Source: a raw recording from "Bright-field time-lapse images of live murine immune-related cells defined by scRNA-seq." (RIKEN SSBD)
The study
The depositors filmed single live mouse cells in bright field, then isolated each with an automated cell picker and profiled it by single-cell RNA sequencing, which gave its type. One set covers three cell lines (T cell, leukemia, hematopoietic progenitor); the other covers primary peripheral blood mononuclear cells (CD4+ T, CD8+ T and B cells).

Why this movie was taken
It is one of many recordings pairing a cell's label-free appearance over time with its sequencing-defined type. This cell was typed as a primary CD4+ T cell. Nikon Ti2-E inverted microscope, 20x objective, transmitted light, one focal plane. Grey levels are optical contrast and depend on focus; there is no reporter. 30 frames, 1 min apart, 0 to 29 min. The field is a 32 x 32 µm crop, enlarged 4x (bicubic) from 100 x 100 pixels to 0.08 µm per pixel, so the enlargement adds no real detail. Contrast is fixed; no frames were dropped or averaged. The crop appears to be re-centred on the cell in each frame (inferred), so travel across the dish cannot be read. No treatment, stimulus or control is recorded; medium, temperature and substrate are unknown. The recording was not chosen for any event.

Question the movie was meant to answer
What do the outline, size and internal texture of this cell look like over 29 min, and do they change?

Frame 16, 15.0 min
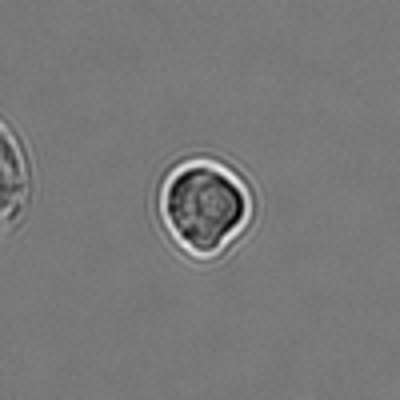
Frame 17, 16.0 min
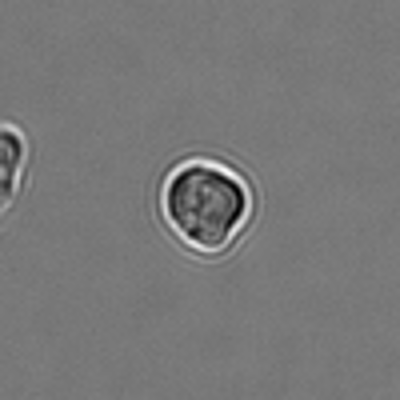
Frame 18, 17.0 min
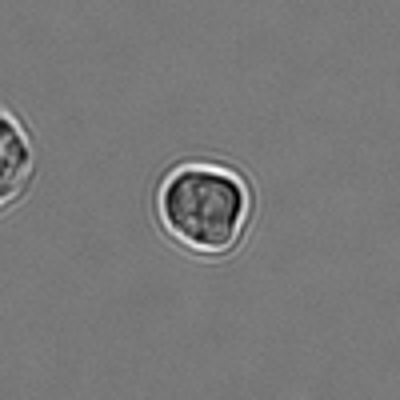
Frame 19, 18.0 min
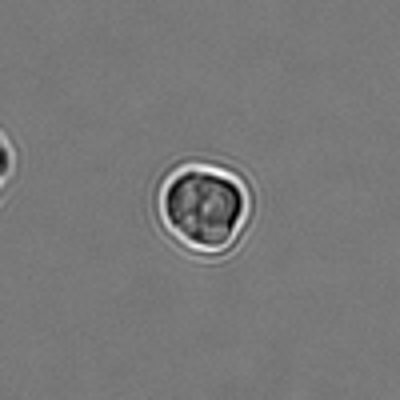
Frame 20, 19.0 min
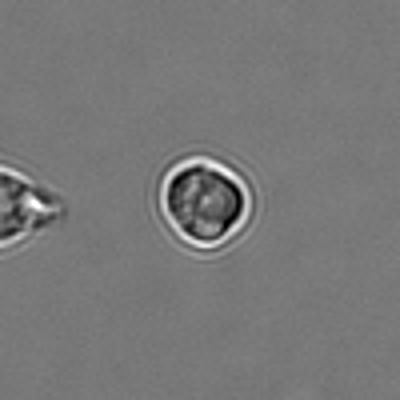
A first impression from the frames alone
The neck hollow disappears from the outline, but a dark wedge persists inside at the same junction beside the new pale patch. Seen: as the concave flank fills out between 17 and 19 min, a dark wedge sharpens where that hollow met the body, between the rounded domain and the brightening pale patch. It still marks the junction near the rim at 25 to 29 min, after the cell has turned. The patch becomes uniform and bright over the same minutes. Inference: if the neck had simply relaxed and the protrusion had merged with the body, the junction should have faded. A lasting crease beside a bright, lens-like compartment fits a protrusion that tipped or folded over or under the body. That would also explain a stepwise loss of about 7% projected area with no re-extension. Alternatives are an off-centre nucleus whose edge meets organelle-poor cytoplasm, or a vacuole. This separates 'retracted' from 'tilted', which the notes left open.

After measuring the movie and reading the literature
Pale pocket and dark wedge replace T-cell bump
In one filmed T cell (1 of 1 event), as a small bump vanished from the outline, a bright round pocket with a dark wedge beside it appeared inside at the same place and lasted to the end, but a single focal plane cannot say whether the bump tipped upward or was drawn in as a more watery pocket.

The test that would decide the cause, a z-stack or refractive-index tomogram, cannot be run on this single-plane movie. What follows is one event in one cell.

Seen. This blood CD4+ T cell starts as a pear with a short bump and a hollow flank. Over 15 min the bump shortens from 1.16 to 0.72 um at constant area. From 16 to 20 min the hollow fills, area drops 7.5% and the bump does not return. At 18 min the dark rim beside the former hollow deepens from about 0.7 to 1.1 um, then to 1.2-1.4 um, against about 0.6 um elsewhere: the wedge. From 19 min a pale round pocket brightens at the bump's base, from -0.01-0.23 of halo brightness to 0.86 by 24 min. Both are present in 11 of 11 frames to the end and turn with the cell. Focus did not drift: rim spacing is 0.703 um before and 0.705 um after. Fixed contrast and no averaging leave no processing step that would make them, although enlargement makes the wedge look finer than its 3-4 native pixels.

Cause, untested. Simulated bright-field images exclude one idea: a uniform cell that simply rounds up shows neither pocket nor wedge. They do not separate the others. A tipped bump fits the area loss better (0.94-0.95 predicted, 0.93-0.94 measured), but with a bump of the measured length it reaches only 0.43-0.57 in brightness and about 0.9-1.05 um in wedge. A drawn-in, nearly watery pocket reaches the brightness (0.65-0.80) but predicts too little area loss (0.96-0.98) and too deep a wedge (1.5-2.4 um). Both predict dark flanks on both sides; the real wedge is one-sided, the other flank fading to 0.5 um. A round cell with a pocket also makes a wedge, so the wedge does not prove a crease and does not separate 'retracted' from 'tilted'. Prior shortening, and brightening that continues after the area has settled, lean toward a pocket. I put the pocket at about 42%, tipping at 33%, a vacuole at 12%. A neighbour enters at 15 min, without visible contact during the event.

Repeat: 0 of 5 other movies shows this; three differ in focus or contrast and two are too textured for the measure to be specific.

Print: the record has no shape analysis and I found no paper. Loss of a T-cell rear protrusion is known (PMC9090490). Only this label-free appearance, in one cell, is left as new.

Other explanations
1. Tipped or folded lobe (the first reader's favourite, about 33%). For: one movement gives patch, deeper rim and area loss; predicted area ratio 0.936-0.952 is nearer the measured 0.93-0.94 than a pocket's. Against: with a bump of the measured length (model extension 0.8-1.0 um; 0.72 measured at frame 16) patch tops out at 0.43-0.57, below 0.65-0.86, and wedge at 0.88-1.06 um, below 1.2-1.4; only longer or larger bumps reach patch 0.60-0.76, which the pre-event outline does not show. Wedge again symmetric in the model. Tilt the other way gives a dark patch (-0.50 to -0.64).
2. Fluid vacuole (about 12%). For: bright, round, lasting. Against: fully watery sphere gives wedge about 2.5 um, too deep; needs coincidence with the bump's loss.
3. Nucleus turned or whole cell rolled (about 8%, may accompany 1). For: interior decorrelates at 16-20 min and the cell later turns bodily; could supply the one-sidedness. Against: one nucleus-plus-dilute-lobe model gave patch only 0.13-0.17.
4. Focus, display or crop artefact (<3%). Against: constant rim spacing.
5. Push by a neighbour as trigger: a motile cell enters the crop at 15 min. No contact is seen at 16-20 min; one coincidence, untestable.

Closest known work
Nearest opened: PMC9090490 (passages): lattice light-sheet 3D shapes of migrating mouse CD8+ effector T cells, with uropod retraction and cases where the uropod vanishes. Same: loss of a T-cell protrusion. Differs: fluorescence, collagen, effector cells. Left as new: only the label-free appearance (pocket plus one-sided wedge) in one CD4+ blood cell.
PMC10562802 (opened, passages): naive human CD4+ T cells in bright field with a 20x objective, rounded or polarized, intermittently adherent. Same: cell class and optics. Differs: no internal optics of a lost bump in the passages read.
PMC5532204 (opened, passages): refractive-index tomograms of mouse blood B, CD4+ and CD8+ lymphocytes. Same: cell types, and the method that would decide. Differs: classification, no such time course in the passages read.
PMC11542918 (opened, passages): giant vacuole in detached cells with disrupted actin. Same: one large watery compartment. Differs: treatment and cell state.
PMC3131241, PMC3619129, PMC3808352 (abstracts only): uropod formation and retraction. PMC7010256 (abstract only): spontaneous polarization of leukaemic B cells.

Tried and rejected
Thresholded-halo outline failed after one frame. Radial contours starting at 15 or 30 px caught the bright patch in frames 22-30 and gave false concavities; fixed at 34 px. My first filing said the wedge jumped only at 19 min; that came from sampling every 8 deg, and the fixed-flank measure puts it at 18 min, so the correction to the first reader is withdrawn. The brightest-spot patch metric picked other places before frame 20; replaced by a fixed place. Body radius as a discriminator is inconclusive: inscribed radius falls 3.12 to 3.00 um, body-side arc fit rises 3.31 to 3.41 um with worse residuals. Area ratio leans to tilt, patch brightness and prior shortening lean to a pocket; the area gap between models (0.02-0.03) is small against 0.32 um pixels. Simulations use guessed indices and numerical apertures (objective NA 0.75 assumed), and their outer ring spacing does not match the data (1.59 against 1.09 um), so they rule out plain merging better than they rank the rest.

